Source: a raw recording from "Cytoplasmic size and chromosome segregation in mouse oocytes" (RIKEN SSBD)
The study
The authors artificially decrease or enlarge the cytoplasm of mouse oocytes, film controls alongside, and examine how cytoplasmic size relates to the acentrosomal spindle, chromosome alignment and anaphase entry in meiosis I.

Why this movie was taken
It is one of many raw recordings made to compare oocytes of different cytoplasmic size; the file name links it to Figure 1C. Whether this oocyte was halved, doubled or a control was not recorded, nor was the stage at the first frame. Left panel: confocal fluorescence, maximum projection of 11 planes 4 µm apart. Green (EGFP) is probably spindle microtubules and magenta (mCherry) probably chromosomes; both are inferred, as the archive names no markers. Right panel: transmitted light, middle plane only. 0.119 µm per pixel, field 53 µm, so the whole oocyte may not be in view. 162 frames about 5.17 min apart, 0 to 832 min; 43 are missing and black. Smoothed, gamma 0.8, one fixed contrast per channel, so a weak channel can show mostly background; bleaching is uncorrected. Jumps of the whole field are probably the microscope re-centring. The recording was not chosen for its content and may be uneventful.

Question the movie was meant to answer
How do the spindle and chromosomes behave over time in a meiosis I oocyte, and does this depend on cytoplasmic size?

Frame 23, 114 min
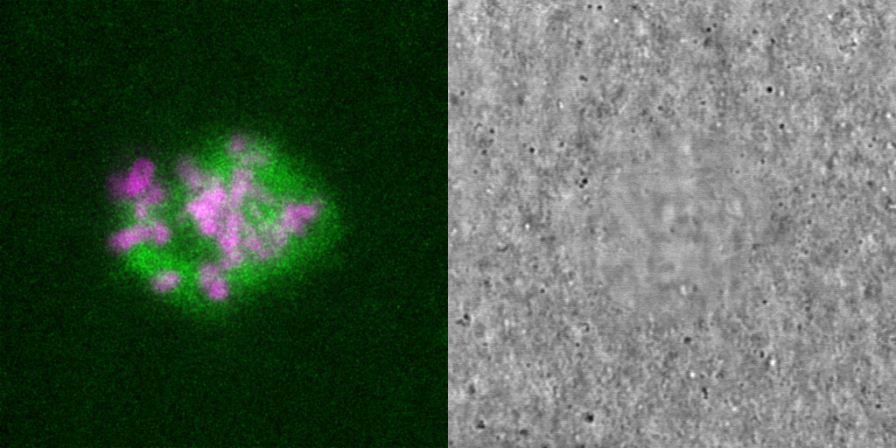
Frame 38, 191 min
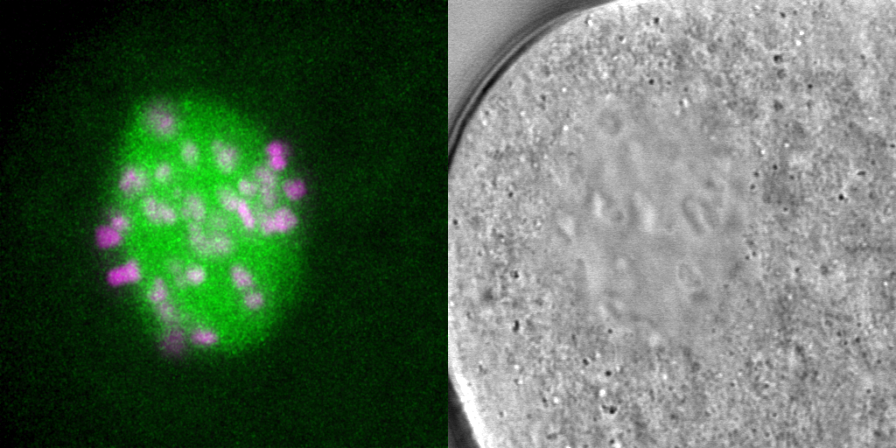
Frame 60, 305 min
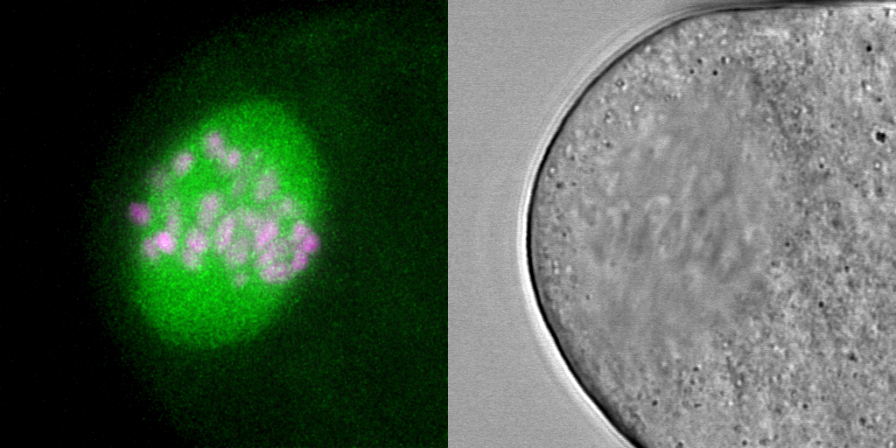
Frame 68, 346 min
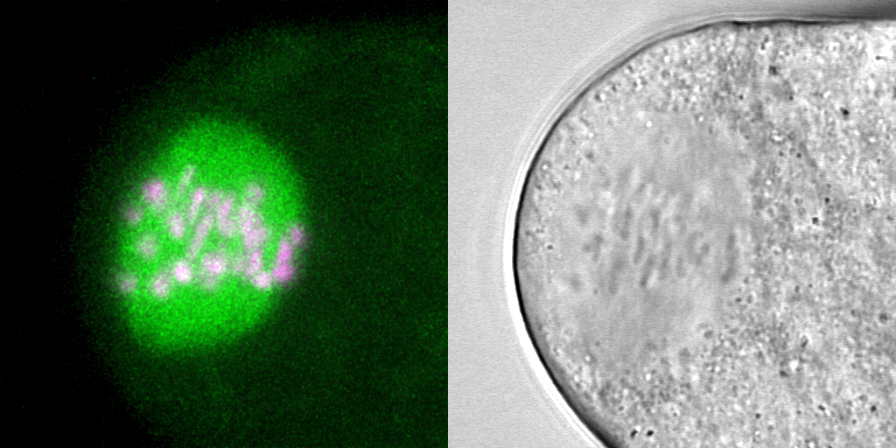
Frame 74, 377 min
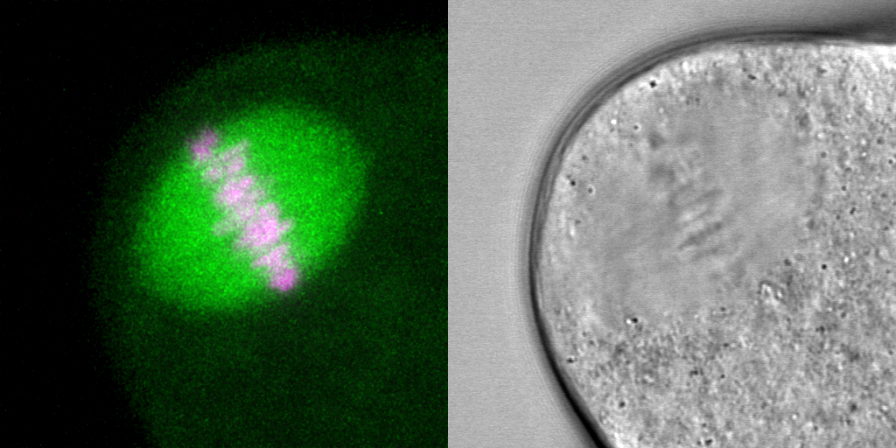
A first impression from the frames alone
The spindle nears the cortex sideways, before its chromosomes congress and before clear bipolarity. Seen: the cortex enters the field by 140 min, and the gap from spindle to cortex falls from roughly 13 µm near 186 min to about 7 µm by 258 min. Chromosomes then still fill most of the spindle, and only one end is clear at 238 min. The flank leads, not a pole. Established: actin-driven migration in mouse oocytes usually moves an assembled bipolar spindle along its axis. Inference: approach here may not need a leading pole, perhaps because the nuclei started off-centre, because cytoplasmic flow carries the whole mass, or because the fused cell is changing shape. Re-centring and cell reshaping could mimic part of it.

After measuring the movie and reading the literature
Fused egg's spindle nears the edge while turning
In one mouse egg containing two nuclei, the chromosome-sorting spindle came several micrometres closer to the cell edge before its chromosomes lined up, moving at a slant first and turning side-on as it slowed, and a single imaging plane cannot say whether the spindle moved or the cell changed shape.

The decisive tests, a whole-cell outline, 3D tilt, cytoplasmic flow and actin inhibition, could not be run here, so what moves the spindle is untested.

Mouse oocytes must bring the first meiotic spindle to the cell edge so that division is very unequal. The usual account is pole-first travel along the long axis. The first reader proposed a sideways approach here, before congression and before clear bipolarity.

The approach is real in the imaged plane, in this one cell. The outline-to-cortex gap falls from 14.1 um at 186 min to 9.0 at 258 and 7.2 at 305. A second boundary method falls too. In-plane re-centring cannot cause it, because each distance is within one frame. It is early: chromosomes form a narrow plate only at 357-377 min.

The rest is weaker. From 191 min chromosomes are already anisotropic with chromosome-light caps at both ends, so an axis is detectable through most of the measured approach. At 190-225 min that axis is oblique, about 46 deg by shape and mostly 8-33 deg by chromosomes. At 220-260 min the two methods disagree: 81-84 deg against 65 deg. Both call it side-on after 260 min, when the approach slows. So 'the flank leads, not a pole' does not hold for the whole approach. The spindle also shortens and rounds (aspect ratio 1.8 to 1.2), making pole and flank hard to tell apart.

Projection matters. Cortex comes from one plane and spindle from a 40-um projection, so tilt or focus could alter gap and angle. Before about 222 min the nearest cortex may be off-field. The cell starts with two nuclei, is probably fused, and its cap radius changes, so reshaping may contribute. By the haze method the gap rises slightly at 340-420 min.

In other movies, one of three (L21, one nucleus) shows a smaller side-on fall before congression, 18.3 to 15.9 um; L3 is borderline, at 17.0 to 15.1 um; L25 does so only with chromosomes largely aligned. All three lie side-on near the cortex at some stage. The behaviour is therefore not special to two nuclei.

Nearest in print is PMC8077531, which states long-axis migration but also that F-actin off-centres chromosomes without microtubules. Non-perpendicular cortical MI spindles and a force model with short-axis and rotational motion are also published. What remains new is one cell's rotation during approach. The source abstract does not mention spindle position; the full paper was unavailable.

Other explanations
1. Cell reshaping or rounding after fusion as sole cause (about 25%). For: fitted cap radius changes from about 33-35 um (222-233 min) to 29-30 um (253-305 min) and later 37-39 um; lower flank is straight. Against: a 3-5 um radius change would not obviously remove about 9 um of depth (inference). Not excluded: no whole-cell outline.
2. Rotation, tilt or focal-plane change, or off-field nearest cortex, as sole cause (about 15%). For: single-plane cortex against a projected spindle; early frames censored at left. Against: the fall continues from 227 to 305 min (22.7 to 18.8 um) with a long arc in view.
3. Cytoplasmic flow carrying the spindle (cannot tell; may coexist). Patch correlation failed: median peak 0.25, at most 4 usable patches per frame pair; granules decorrelate within 5 min.
4. Microscope re-centring (about 1%): in-plane re-centring cannot change a within-frame distance; z re-centring falls under rival 2.

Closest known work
Nearest: PMC8077531 (passages opened): the mouse MI spindle does not rotate or oscillate during metaphase and migrates straight to the closest cortex along its long axis; F-actin off-centres chromosomes when microtubules are disrupted. Same: movement to a near cortex, no leading pole strictly needed. Left as new: the axis turning toward parallel during a prometaphase approach, in one two-nucleus cell.
PMC6168559 (passages opened): pole-first migration is usual and most oocytes start anaphase perpendicular, but non-perpendicular cortical spindles occur (n=14 measured, midzone 7.1 um from cortex); cites others' parallel MI spindles that later rotate. Differs: measured at anaphase onset.
PMC6959240 (passages opened): FMN2 actin pushes the spindle; the force model includes long-axis, short-axis and rotational motion. Differs: simulation and unfused cells.
PMC7341875 (passages opened): measures only bipolar horizontal spindles. PMC7125192 (passages opened): chromosome migration depends on F-actin. PMC8448345 (abstract only): parallel spindle and rotation in MII.

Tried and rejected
First cortex segmentation missed the boundary in most frames; replaced and checked by overlay. Image velocimetry unusable. Free circle fits before 196 min unreliable from short arcs (radius 17.7-33.6 um at frames 35-38); fixed radii used. Texture segmentation failed in L25; haze boundary used instead. Late L25 angles jump (25-87 deg) and were not relied on. Changed on rechecking with every usable frame by one method: my earlier sparse reading that the gap in L21 was flat before congression, giving 0 of 3 repeats, was wrong; it falls slowly. My earlier statement that the later half was side-on was also too firm, because the haze method gives 65 deg, not 81-84, at 220-260 min. The idea that side-on lying is special to this cell was dropped (3 of 3 others).

